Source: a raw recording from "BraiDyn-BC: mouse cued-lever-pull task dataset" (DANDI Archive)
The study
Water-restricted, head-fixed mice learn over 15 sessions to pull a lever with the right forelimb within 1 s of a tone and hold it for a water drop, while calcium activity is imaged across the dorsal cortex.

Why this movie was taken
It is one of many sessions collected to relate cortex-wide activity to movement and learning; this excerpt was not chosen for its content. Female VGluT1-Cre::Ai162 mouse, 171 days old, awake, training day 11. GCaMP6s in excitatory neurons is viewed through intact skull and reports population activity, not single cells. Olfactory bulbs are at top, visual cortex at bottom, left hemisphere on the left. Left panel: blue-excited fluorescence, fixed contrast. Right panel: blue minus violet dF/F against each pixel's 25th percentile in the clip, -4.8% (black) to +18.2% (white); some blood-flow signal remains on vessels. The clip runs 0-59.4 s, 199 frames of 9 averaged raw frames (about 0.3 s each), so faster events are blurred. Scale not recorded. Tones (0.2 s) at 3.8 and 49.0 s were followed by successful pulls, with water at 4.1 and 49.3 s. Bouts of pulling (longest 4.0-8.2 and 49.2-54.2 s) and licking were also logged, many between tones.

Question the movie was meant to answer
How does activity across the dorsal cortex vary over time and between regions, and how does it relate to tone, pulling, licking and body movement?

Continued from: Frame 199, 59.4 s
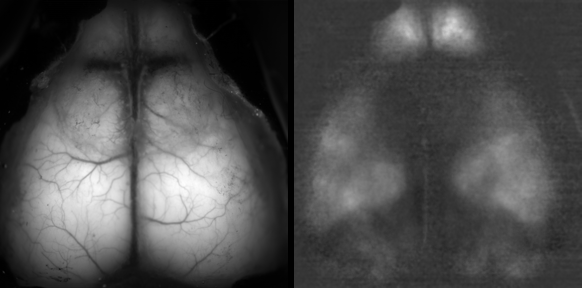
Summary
Excitatory neurons across the dorsal cortex, reported in bulk by GCaMP6s, kept switching between a few mostly symmetric states. Thalamic input, callosal fibres, corticocortical loops and arousal probably link the areas in each. In one, both somatosensory body maps were active (17.4-17.7, 21.0, 36.9, 58.8 s), usually just after a lever pull. In another, retrosplenial, cingulate, frontal and often visual areas rose while somatosensory cortex was low (1.8, 23.1, 30.0, 35.1, 44.1 s).

Visual cortex surged strongly at 2.7, 32.4, 34.5, 38.7, 39.3 and 47.4 s without a tone, several times left-biased. Lopsided states (16.8 s), a deep trough (22.2 s) and near-global activation (23.7, 45.3 s) came between.

After both tones the body maps became active for seconds while midline areas were quiet (5.1-7.8, 51.0-53.4 s). Logged pulling, licking and body movement probably sustained them. The left map led the second pull (49.2 s), but soon both sides were active. The last map was dimming at 59.4 s.

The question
The movie answers this partly. Activity varies within a second and between regions: compare the midline-frontal state at 35.1 s, the visual surge at 39.3 s and the body maps at 59.4 s. Left and right limb areas move almost together (correlation 0.95), left and right V1 much less (0.53). Somatosensory and midline activity often exchange but are not strict opposites (correlation -0.07 overall).

Movement relates most clearly to the body maps. In two-second averages, somatosensory activity follows body movement (correlation 0.78), while midline and visual activity do not (about -0.1). After the 16 uncued pulls it rose in 12, by 2.5% on average, more than chance alignment gives, and a session of the same mouse three days earlier agrees (12 of 14). Many of these pulls had no lick contact, so licking is not required. Body maps are therefore tied to pulling and body movement, not to rewarded trials alone.

No distinct auditory response appeared. Tone, pull and water fall within about 0.3 s, so they cannot be separated. The left lead at 49.2 s fits right-forelimb control but was absent at most pulls. Two trials cannot show learning.

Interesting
1. The midline network often rises toward an uncued pull and hands over to the body map (35.1 to 36.9 s; 23.1 to 24.0 s). It rose by pull onset in 12 of 16 cases, beginning about a second earlier, but the earlier session showed this only weakly. It could prepare the movement, or reflect arousal. Confidence is moderate to low. More uncued pulls with face and paw video, and silencing midline cortex before pulls, would test it.

2. Visual cortex surges and stops within about half a second, and V1 separates from its neighbours: it falls below baseline while midline and frontal areas stay active (35.1 s). The swings at 34.5-39.3 s are present without blood-flow correction, so I am confident they are not made by it. The strongest come with a tiny brain shift, far too small to cause them, and usually with low body movement. Eye movements are a candidate, since saccades excite V1 through retinal and pulvinar input in other mice [PMC9534749]. Changing side bias (left at 38.7 s, right at 43.2 and 57.3 s) would fit gaze. Eye tracking in darkness would test it.

3. The olfactory bulbs often darken in the midline-visual state (35.1, 39.3 s) and brighten with the body maps (59.4 s; correlation with somatosensory cortex 0.75), with exceptions. Sniffing coupled to facial movement, or arousal, could link them. Confidence in a neural cause is low to moderate: the change is in the uncorrected fluorescence, but movement could still contribute. Recording breathing and whisking, and GFP control mice, would distinguish these.

